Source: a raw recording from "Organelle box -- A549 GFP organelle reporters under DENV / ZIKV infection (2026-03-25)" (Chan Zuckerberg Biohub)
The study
Live A549 human lung adenocarcinoma cells, each well carrying one GFP-tagged organelle marker (NPM1, H2BC21, ACTB, SLC3A2 or G3BP1), were imaged in 3D every 6 h on a spinning-disk confocal: two uninfected wells, one Dengue-infected and one Zika-infected. The collection allows organelle markers to be compared with and without infection.

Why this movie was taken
It is one uninfected control field (well B5) of the G3BP1 set, which has 17 uninfected, 9 Dengue and 9 Zika fields. It was not chosen for what it shows and may be uneventful. Left: GFP-tagged G3BP1, a marker for stress granules, as a maximum projection that may not span the cells' whole depth; gamma 0.7, fixed contrast, and the brightest parts can saturate. Right: label-free phase of the same field, one plane, reconstructed from brightfield. There are only 4 frames, at 0, 6, 12 and 18 h after the first; 0.353 µm per pixel. No virus was added to this well. Cells can move, divide or detach unseen between frames. Bleaching, drift and focus were not corrected. Fields of one well may overlap and are not independent replicates.

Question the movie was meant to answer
Without virus, how is G3BP1-GFP distributed in the cells, and do its distribution, its brightness, or the number and shape of the cells change over 18 h?

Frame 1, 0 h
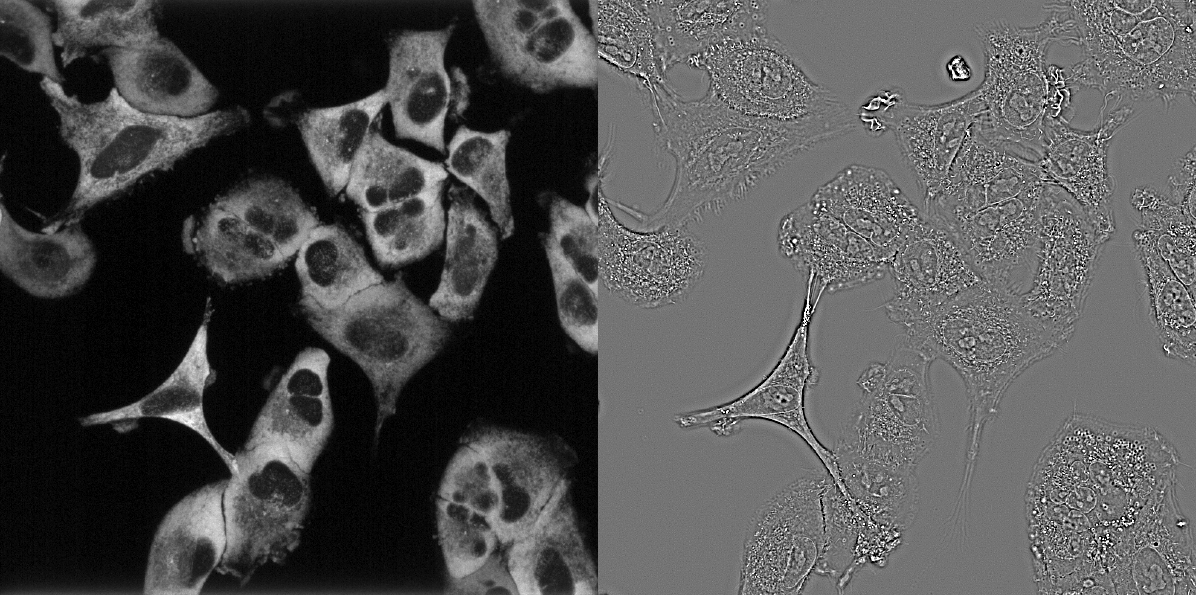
These A549 cells are resting: G3BP1 is spread through their cytoplasm rather than gathered into stress granules. G3BP1 is an RNA-binding protein. In other work, when stress such as eIF2α phosphorylation halts translation, mRNAs released from ribosomes bind G3BP1 and condense with it into bright granules, while flaviviruses can interfere with that response [PMC6613768]. This uninfected well asks what the protein and the cells do over 18 h without virus.

G3BP1-GFP fills the cytoplasm to the cell edges and is largely excluded from the nuclei, which stand out as dark ovals. The few faint specks are too sparse and weak to call stress granules. Partial nuclear signal in some cells may be cytoplasm above or below the nucleus, merged by the projection.

The cells are subconfluent epithelial islands, pressed together along narrow seams, with free edges drawn into thin fibres. Several pairs of neighbours, including a rounded, rather dim pair and two cells of the lower-right group, hold lobed nuclei that face each other across a thin seam. They are probably sister cells from recent divisions, so their paired nuclei are not evidence of failed cytokinesis. Other cells have two nuclei or a lobed one with no seam between, which failed cytokinesis or faulty nuclear re-formation could produce in a carcinoma line. One slender cell with three processes is brighter than its flat neighbours, probably because it is thicker, though higher expression is possible. No cell is clearly in mitosis, and small refractile bodies beside the upper island, with little GFP, are probably dead-cell remnants.

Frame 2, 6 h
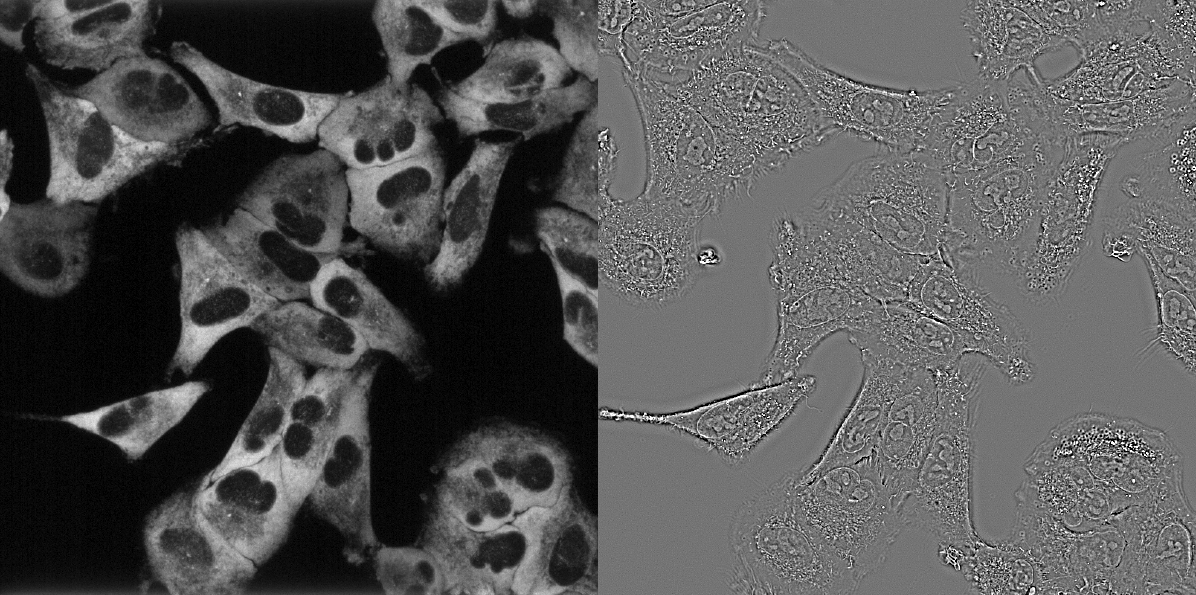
The cells remain unstressed while they crawl, spread and join up: G3BP1 is still diffuse in their cytoplasm. A handful of specks are now brighter, but they sit singly and no cell carries the scattered granules of a stress response. The nuclei look more sharply excluded, probably because flatter cells have less cytoplasm above and below them, though a different focus could do the same.

The separate islands now form an almost continuous chain. One elongated cell bridges the upper-left group to the central one. The rounded pair appears to have spread into broader cells sharing a long seam; they are still dimmer than most neighbours and their nuclei still face each other, as expected of sister cells flattening after division. Active protrusion and new cell-cell adhesion probably drive the joining. The middle and lower groups contain more cells, and the field now holds about 36 against about 29, but six hours could hide either division or immigration, and no cell is caught in mitosis.

The upper pair also seems to persist. One of its cells has a bean-shaped nucleus with a small separate body beside it, probably a micronucleus, and the other still has several nuclear lobes or bodies, so these irregular nuclei last at least 6 h. The slender cell may have become the spindle-shaped cell with a long tail, but its identity is uncertain.

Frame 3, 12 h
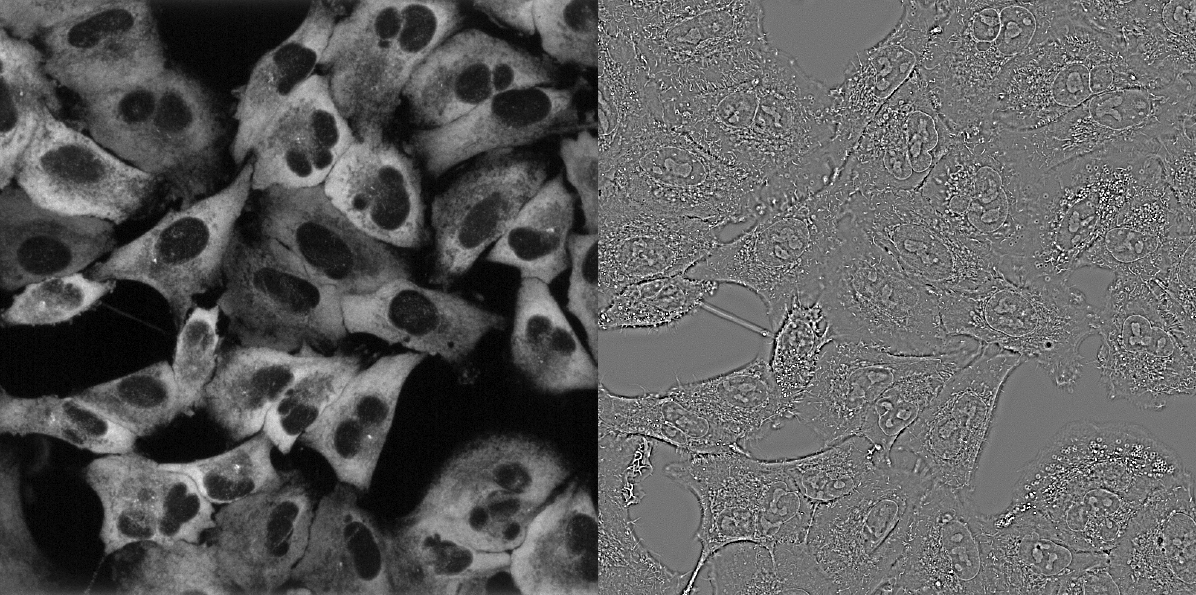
The cells keep filling the open substrate without a stress response. G3BP1 is still diffuse in their cytoplasm, at much the same overall brightness. Several cells carry one or a few brighter specks beside the nucleus, about as many as 6 h earlier. A stress response would typically scatter many granules through the cytoplasm, so these are more likely small aggregates, autofluorescent lysosomes or minor constitutive condensates.

More cells now occupy the field, about 41, and they cover roughly three quarters of it against just over half at 6 h. That fits proliferation plus immigration, though again no mitosis is caught. Two compact, bright cells face each other across a gap, linked by a thin straight strand, nearly 30 µm long and containing faint G3BP1-GFP. They could be daughters still joined by a cytokinetic bridge, but a nanotube or retraction fibre is equally possible. The spindle-shaped cell can no longer be identified with confidence; it may be among the cells now here.

The lower-right nuclei belong to a group of separate, closely pressed cells. One cell within it appears to keep three nuclear bodies or lobes, as at 6 h, while the neighbour along the free edge has a single oval nucleus. The three-bodied state is therefore probably long-lived rather than a brief post-mitotic one. The upper pair likewise keeps its lobes and small extra nuclear body.

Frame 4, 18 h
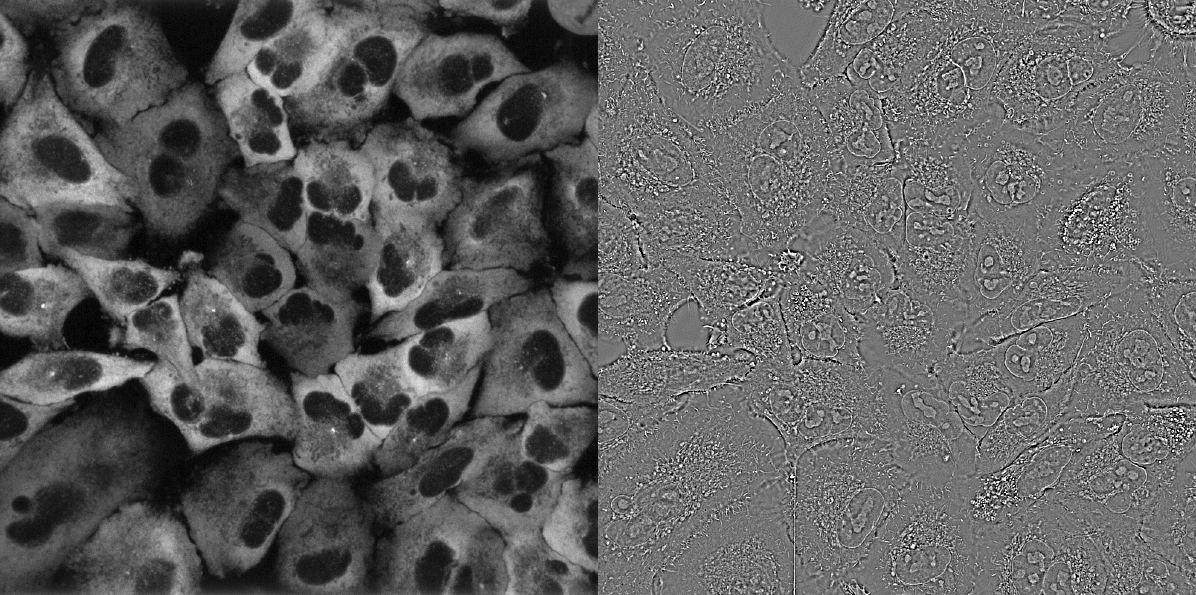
The cells have nearly closed the monolayer, and crowding has not triggered stress granules: G3BP1 stays diffuse in the cytoplasm and excluded from nuclei, at broadly similar brightness. The few specks still sit singly or in small clusters beside nuclei, often in a nuclear indentation. That pattern argues against a cell-wide translational arrest.

Division is now caught directly. At the upper right edge, a rounded cell with radiating retraction fibres has evenly spread G3BP1-GFP and no oval nucleus; instead a narrow dark bar crosses it, as expected of a metaphase plate seen edge-on, with condensed chromosomes excluding the cytoplasmic protein. The frame border cuts the cell, so its exact stage is slightly uncertain.

Division also looks like a major source of the new cells. Two dim central cells with large oval nuclei have been replaced by about four smaller, similarly dim cells, mostly with lobed nuclei, as if each divided and passed on its low G3BP1-GFP level, though immigration remains possible. Some lobed nuclei may therefore be newly re-formed after mitosis. In the lower-right group, a cell with three nuclear lobes or bodies is still present, so others are probably long-standing.

The strand-linked pair can no longer be traced, so the strand's nature is unresolved. The blurred, dim cells at lower left are probably flatter or outside the sharpest focus, rather than losing G3BP1.

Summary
G3BP1 is an RNA-binding protein. In other work it stays dispersed while translation runs and condenses with stalled mRNAs when stress blocks translation. In these uninfected cells it remained dispersed through the cytoplasm and largely excluded from nuclei, with no granule-rich cell at any time point.

Around this steady state, the population grew and spread. At 0 h the cells formed separate islands with free edges and thin fibres, and several neighbours looked like recent sister pairs. By 6 h they had crawled, flattened and joined into a nearly continuous chain. By 12 h they had filled much of the open substrate, and two compact cells were linked by a strand. By 18 h they formed a nearly closed sheet of often smaller cells. The count, including cells cut by the border, rose from about 29 to 36, 41 and 49, and cell cover from about 45% to 86%. That growth equals a doubling in about 24 h, close to the 21 h between divisions measured for A549 cells elsewhere [PMC4964947], so division alone could supply it, although immigration cannot be excluded. One rounded cell at the edge at 18 h, crossed by a dark bar like a metaphase plate, shows that cells were still dividing.

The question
Without virus, G3BP1-GFP is diffuse and cytoplasmic, and all four frames show this clearly. Its distribution hardly changes: a handful of bright perinuclear specks are present from 6 h on, about five or six in the whole field, without the scattered granules expected of a stress response. This absence is meaningful, because a Zika-infected field of the same set shows hundreds of such spots by 12 and 18 h and a Dengue-infected field shows dozens, while two fields from another uninfected well show eight or fewer. Brightness is stable: the typical signal within cells falls by only about 7% over 18 h, though it varies between cells, and thickness, focus and bleaching prevent a firm statement about protein level. Cell number rises about 1.7-fold, and shapes shift from spread or spindly to packed and polygonal.

The movie therefore answers well for distribution and crowding, reasonably for brightness and only partly for the source of new cells. Granules that came and went between frames would be missed. One field cannot represent the well.

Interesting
1. Perinuclear specks, the brightest of them present from 6 h, often sit in nuclear indentations. They could be aggregates near the centrosome, lysosomal autofluorescence or small condensates. I am moderately sure they are not typical stress granules. Staining for TIA1, pericentrin and LAMP1, unlabelled cells, and cycloheximide, which inhibits stress granules [PMC10824102], would separate these.

2. Many cells have lobed or multiple nuclei. One cell in the lower-right group appears to keep three nuclear bodies from 6 to 18 h, and a cell of the upper pair keeps a small micronucleus-like body from 6 to 12 h, while other lobed nuclei appear in probable new daughters. Failed cytokinesis, faulty re-formation of the envelope after mitosis or a misshapen envelope could each contribute; the abnormality is fairly certain, its cause is not. Ten-minute imaging of H2BC21-GFP with a membrane dye, plus lamin staining, would test this.

3. The cell along the free edge of that lower-right group carries many refractile, droplet-like bodies, which form an arc toward its free edge at 6 and 12 h. They may be lipid droplets or lamellar bodies, which other work reports in A549 cells [PMC7846596], or vacuoles. Their identity is a guess; BODIPY, LAMP1 and ABCA3 labelling would help.

